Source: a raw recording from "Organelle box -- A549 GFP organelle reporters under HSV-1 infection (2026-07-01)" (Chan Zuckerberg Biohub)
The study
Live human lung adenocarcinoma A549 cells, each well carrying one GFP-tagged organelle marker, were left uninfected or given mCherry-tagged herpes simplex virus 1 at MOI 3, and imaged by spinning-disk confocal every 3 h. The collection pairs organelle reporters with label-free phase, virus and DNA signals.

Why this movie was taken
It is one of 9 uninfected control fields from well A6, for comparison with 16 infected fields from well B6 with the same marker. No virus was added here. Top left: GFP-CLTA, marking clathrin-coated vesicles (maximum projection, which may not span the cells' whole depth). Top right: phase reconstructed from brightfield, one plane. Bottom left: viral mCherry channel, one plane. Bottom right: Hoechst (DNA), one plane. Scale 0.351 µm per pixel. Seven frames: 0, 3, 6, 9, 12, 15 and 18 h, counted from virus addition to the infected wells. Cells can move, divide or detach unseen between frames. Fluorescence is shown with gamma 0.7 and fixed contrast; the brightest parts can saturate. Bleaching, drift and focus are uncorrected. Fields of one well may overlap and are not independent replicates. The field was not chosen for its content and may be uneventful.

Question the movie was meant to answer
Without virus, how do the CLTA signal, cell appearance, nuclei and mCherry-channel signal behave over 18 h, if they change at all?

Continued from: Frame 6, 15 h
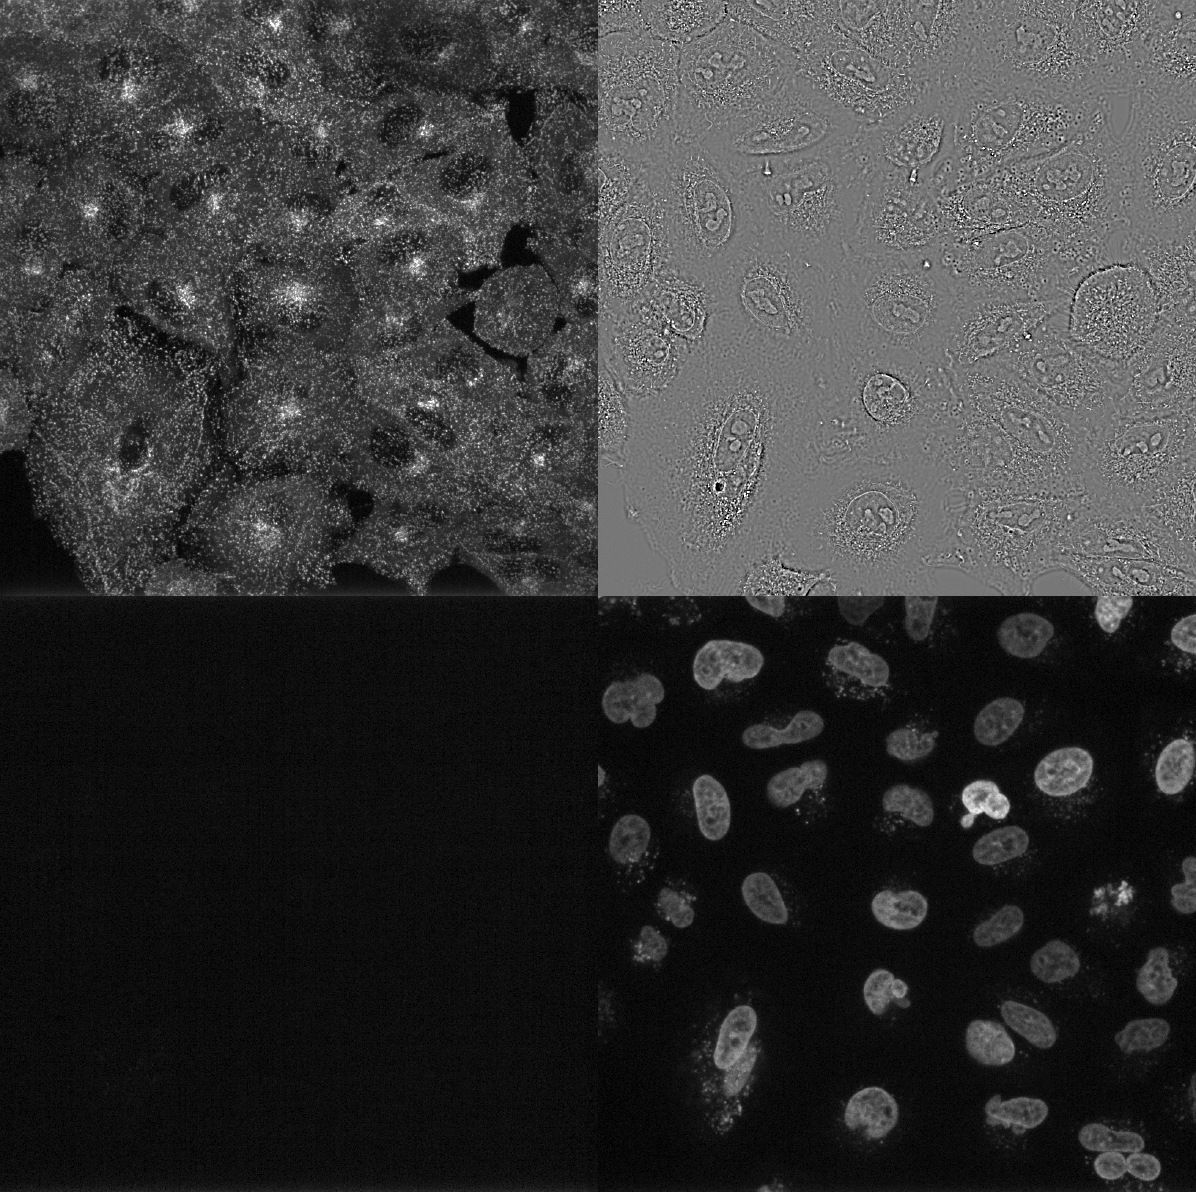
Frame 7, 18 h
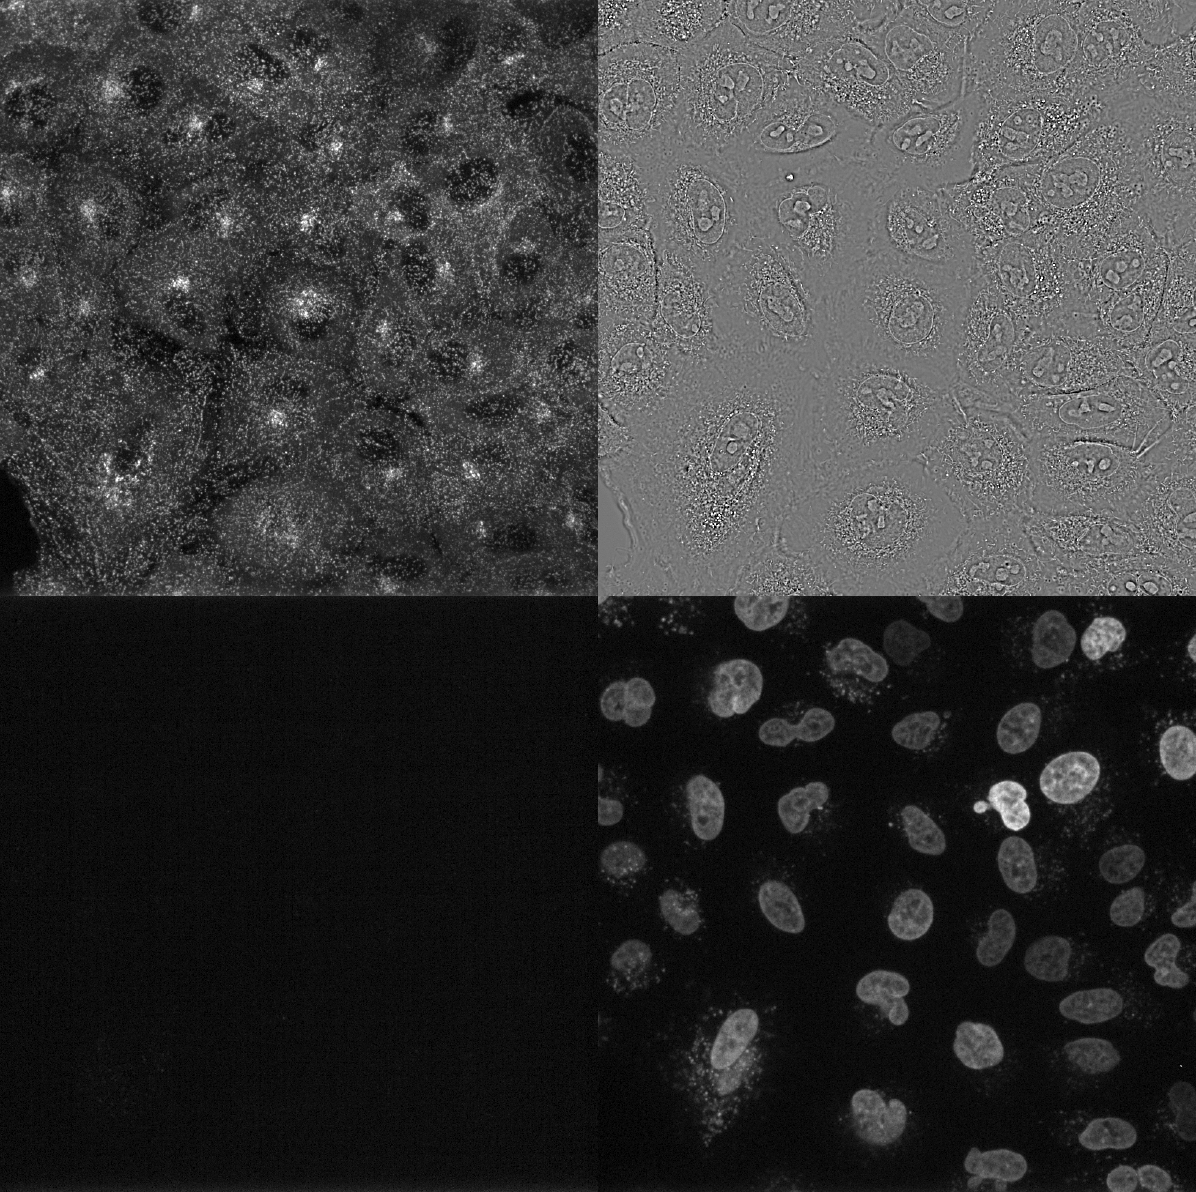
The dividing cell completes mitosis, and the layer becomes almost confluent, with under 1% of the field still open. Where its scattered chromosomes lay at 15 h, two small, smooth interphase nuclei now sit close together, supporting the prometaphase reading. The daughters have spread again and closed the gaps opened by rounding, leaving a substantial opening only at the lower-left margin.

GFP-CLTA keeps both pools. Peripheral puncta are as dense as at 0 h but about a fifth dimmer, and most of that loss had already happened by 6 h. Bleaching, focus or changing cell height could explain so gradual a decline, so it does not show reduced endocytosis. In a large lower cell, the compact cluster has loosened into scattered patches while the nucleus has become notched. Its visible nucleoli argue against current mitosis, although early preparation for division or organelle repositioning remains possible.

The dumbbell nucleus keeps a neck of about 5 µm between its lobes, so the constriction has persisted for 3 h without clear narrowing. The bright-DNA nucleus holds its bud farther out than at 15 h. Both cells remain spread, favouring persistent nuclear abnormality over rapid death. The mCherry channel stays essentially dark. Over 18 h, this control shows gap closure, division and reversible clathrin rearrangement without a rise in mCherry-channel signal.

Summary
A549 cells recycle membrane using clathrin coats. GFP-CLTA marks peripheral puncta and a perinuclear cluster, probably trans-Golgi and endosomal coats. At 0 h the cells form patches separated by open substrate. A contracted, knobbly cell and a blebby lower patch spread by 3–6 h, and migrating cells close most of the central gap by 6–9 h. Open substrate falls from about 17% of the field to under 1%. A rounded cell with compact DNA at the upper edge at 3 h was probably in mitosis; paired compact DNA masses at 12 h are the first clear division. More nuclear pairs appear by 15 h, beside a rounded cell with scattered chromosomes and no central clathrin cluster. By 18 h two interphase nuclei occupy its place, and one substantial opening is left. In five pairs at 12 and 15 h, each nucleus holds about 40–60% of the parent's Hoechst signal in the imaged plane, supporting division.

Both clathrin pools persist in the population, but individual clusters loosen, flank the nucleus or become compact again as cells move and divide. Cell links across 3 h gaps, and hence daughter assignments, are inferred. Single coat turnover is too fast to follow here.

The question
Largely answered for this field. Without virus, CLTA keeps both pools at 0–18 h. Peripheral puncta keep their density but dim by about 23%, mostly by 6 h; two other control fields of this well dim by roughly 13–14%. Their apparent width does not change, but is near the resolution limit. Bleaching, focus, cell thickness or a real change cannot be separated. Cells spread, close gaps (0, 6, 9 h) and divide (12, 15, 18 h). Nuclei in view rise from about 33 to 42; median nuclear area stays near 200–240 µm², although new daughters are smaller. Median Hoechst signal falls by about a third, beginning before the clear divisions and also seen in the other control fields, so dimming alone does not mark division. Lobed forms persist. The mCherry channel stays essentially dark; its faint specks, mainly in the puncta-rich cell, fade after 0 h and are weakly visible again by 18 h, which does not amount to a rise. In an infected field shown at the same contrast, mCherry fills many cells by 12 h. Cluster loosening, rounding and nuclear lobing therefore occur without infection. Fields of one well are not independent, so this cannot give general rates.

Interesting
1. The cell with intensely bright DNA is contracted at 0 h, then re-spreads and keeps a lobed nucleus, with a bud from 6 h, to 18 h. Its nucleus enlarges but stays about three times brighter than its neighbours. It may be a survivor of failed division or stress rather than a dying cell. Survival is fairly sure if tracking is right; the cause is unknown. Faster imaging with lamin and caspase reporters, plus DNA content measurement, would test it.

2. The large binucleate cell keeps abundant Hoechst puncta, and no division of it is seen. Faint mCherry-channel specks tend to coincide with such puncta, as broad-spectrum autofluorescence would. It could be senescent, with dye or lipofuscin in lysosomes. This is speculative. Unstained spectra, LysoTracker, β-galactosidase staining and EdU would test it.

3. A nucleus that is probably a new daughter at 15 h is dumbbell-shaped, and keeps a neck about 5 µm wide at 18 h. Its Hoechst signal is about half the parent's, so the two lobes together fit one daughter. The shape could reflect a chromatin bridge, a damaged lamina or squeezing; a second division is unlikely so soon. Confidence in the shape is moderate, given one focal plane. Z-stacks with H2B and lamin reporters would distinguish these.

